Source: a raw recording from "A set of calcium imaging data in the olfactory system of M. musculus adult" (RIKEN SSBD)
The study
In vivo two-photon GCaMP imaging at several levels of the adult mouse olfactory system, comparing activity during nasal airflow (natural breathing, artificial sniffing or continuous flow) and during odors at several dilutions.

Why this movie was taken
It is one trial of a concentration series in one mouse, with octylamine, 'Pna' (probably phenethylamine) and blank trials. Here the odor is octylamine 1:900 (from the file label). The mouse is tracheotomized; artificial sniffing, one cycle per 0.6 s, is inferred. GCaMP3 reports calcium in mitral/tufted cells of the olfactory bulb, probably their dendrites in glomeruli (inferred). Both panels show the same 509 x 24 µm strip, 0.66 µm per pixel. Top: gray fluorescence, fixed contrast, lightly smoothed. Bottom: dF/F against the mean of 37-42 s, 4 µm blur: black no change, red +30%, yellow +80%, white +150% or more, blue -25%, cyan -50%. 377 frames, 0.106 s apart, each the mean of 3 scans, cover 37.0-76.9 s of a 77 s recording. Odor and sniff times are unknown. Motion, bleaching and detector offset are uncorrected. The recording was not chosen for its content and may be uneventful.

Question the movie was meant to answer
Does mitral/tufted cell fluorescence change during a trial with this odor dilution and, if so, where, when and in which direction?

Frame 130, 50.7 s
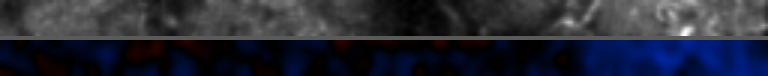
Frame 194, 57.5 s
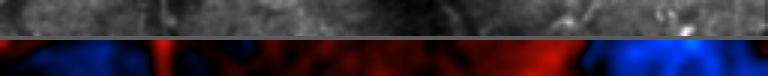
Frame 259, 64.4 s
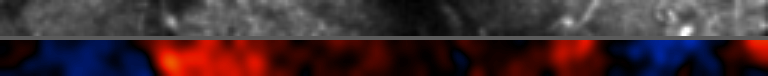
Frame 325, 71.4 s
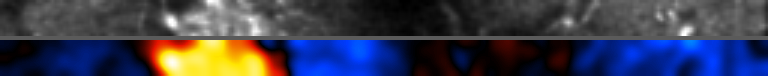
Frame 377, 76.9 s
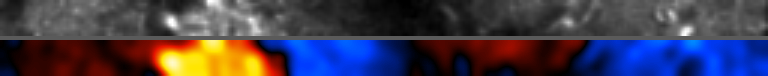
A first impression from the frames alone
When the sniff rhythm stops, two adjoining units move sharply in opposite directions. Seen: between 70.0 and 71.2 s the late unit steps from about 50% to about 80% while the gap-side tissue falls to about 20% low, across a border of roughly 10-20 µm. From the notes: the fall occurs in the blank, and the unit also rises after 70 s in 'Pna' trials. Inference: one change of airflow may remove drive from one glomerulus and boost another, by disinhibition, by steadier odor delivery, or by release from rhythmic inhibition.

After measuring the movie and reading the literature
Stopping sniffs splits two neighboring smell-map units
In one mouse, when artificial sniffing appears to stop, one patch of the smell center goes quiet within a second in all five trials, while the patch beside it becomes more active, clearly in three trials; why it does so is untested.

The cause of this event cannot be tested here: there is no airflow record, no imaging of sensory axons, no drug and one trial per condition in one mouse. One test I could run went against my preferred account, as told below.

What is seen is firm. Glomeruli, the bulb's odor-processing units, can be driven by odor and by moving air. A regular 0.6 s ripple, inferred to be artificial sniffing, ends at 70.0 s. In this movie the gap-side unit drops from +3% to -21%, nearly all by 70.5 s and below its former sniff troughs. The late unit beside it ramps from about +51% to +99% over 3 s. The gray panel alone shows both changes across a border of 12-16 µm, so colour scale, blur and baseline choice did not make them. Motion is at most a quarter pixel.

The gap-side fall occurs in five of five trials, blank included, so it needs no odor. It fits rats in which some mitral cells are silent without nasal flow. The late unit's rise is clear by 71-72 s in three of five: immediate in octylamine 1:900, about 0.4 s late in both Pna trials. In the blank it is small and starts about 1.7 s late. In octylamine 1:300 it lies within earlier wandering and begins before the stop. The simultaneous opposite step is thus clear in this movie only.

Why the neighbour rises is open. Disinhibition, the first reader's main idea, predicts a rise tied to the fall. In the blank the rise lags the completed fall by about a second, the sizes are uncorrelated over five trials, and the late unit pulses nearly in step with its neighbour. Five trials are too few to exclude it. I lean toward odor building up once clean-air washout ends: the right-hand glomerulus falls in the blank but rises in octylamine 1:300, which had recruited it, and Short and Wachowiak proposed the converse for single inhalations. Yet across all regions and odor trials, earlier recruitment does not predict the step (rho -0.14, n 20), the stronger octylamine gives the smaller late-unit rise, and the Pna rise needs an extra assumption. I give build-up 40%, disinhibition 25%, slow rebound 20%.

The likely source paper could not be read and may already show this. What remains new is narrow: adjoining output units moving oppositely at the end of a sniff train. Stopping flow with and without flushing the nose, while imaging sensory axons, would decide.

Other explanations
1. Disinhibition: loss of airflow drive in neighbours releases the late unit (first reader's lead idea). About 25%.
 For: adjacency, opposite sign, simultaneous start in octylamine 1:900, rise in 5 of 5 by 73-74.8 s; the gap-side fall is also smallest in the blank, where the early rise is absent.
 Against: in the blank the fall is complete by 70.6 s but the rise begins at about 71.7 s. Late-unit step vs gap-side fall over 5 trials: rho -0.4, p 0.50 at 71-72 s; rho 0, p 1.0 at 73-74.8 s; n 5 cannot exclude it. The late unit is sniff-locked nearly in phase with the gap side (69 vs 81 deg, blank), so no antiphase suppression. GABA block not available.

2. Release from rhythmic inhibition, or slow rebound after pulsed input. About 20%.
 For: slow rises in late, left and mid regions in all 5 trials by 73-74.8 s (gray panel), partly an undershoot recovery in left.
 Against: gap and right regions do not rebound in blank or Pna trials. The gap side does partly recover in octylamine 1:300 (-0.19 to -0.10).

3. Steadier odor delivery by continuous flow. About 5%. Against: gap side falls below its sniff troughs; odor is probably off at about 62 s. No flow record, so not excluded.

4. Artefact (motion, focus, bleaching, splice). Under 5%. At most 0.25 px shift, opposite signs side by side, sign depends on glomerulus and trial, seen in gray too.

5. Late unit's own wandering. About 10% for octylamine 1:900; likely for 1:300; not for Pna.

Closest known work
Nearest: PMC3027679 (opened). Double-cannulated rats, deodorized nasal airflow on vs off: 12 of 45 mitral cells air-sensitive, many silent with flow off, rhythm lost. Same: explains the gap-side fall. Differs: spikes, no odor carried across the switch, no neighbour rising.

Nearest for the rise: PMC6597857 (Short & Wachowiak 2019; opened). Mouse, artificial inhalation, two-photon GCaMP: inhaling clean air suppresses 21 of 231 superficial tufted and 2 of 89 mitral cells, and some OSN inputs; removal of endogenous odor proposed. Differs: single inhalations at 0.25 Hz, no end of a sniff train, no adjoining units moving oppositely in the passages read.

PMC8059884 (opened): inhalation can lower glomerular glutamate, likely by clean air; MT suppression nearly always accompanied by glutamate suppression, little evidence for lateral inhibition. No sniff stop in passages read.

PMC7378796 (opened in part): sniff-locking of OSN and MT signals in GCaMP. PMC3166066 (opened in part): blocking the olfactory nerve neither raised nor lowered bulb unit activity; rat, spikes.

PMC6474342 and PMC5830510: tried, not in the open collection.

Left as new: only the opposite movement of adjoining M/T units at the end of a sniff train, with a rise that depends on the odor trial. Not found in what I could read; source paper unread.

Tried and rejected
- Motion artefact: no shift above 0.25 px at 70 s in three windows and five movies. The same test found a 0.5 px shift in the left window between 50-54 and 57-60 s in all 4 odor trials, though new odor-evoked signal there may mimic a shift.
- Colour scale, blur or baseline window as the cause: rejected, gray panel shows both changes.
- Antiphase sniff-locking of the late unit: not found.
- Late-unit rise proportional to gap-side fall: not found, n 5.
- Pre-stop odor recruitment predicting the step over all regions: came out against odor build-up, rho -0.14.
- Octylamine 1:300 as a clear repeat: rejected.
- Octylamine carry-over into Pna trials: suggested by file order (blank 12, octylamine 14-15, Pna 20-22), but the rise did not shrink from 20 to 22 (+0.22, +0.26); unresolved.
- Wording search in PMC3027679 found nothing; rereading found the on/off experiment. One search failed, limit reached.

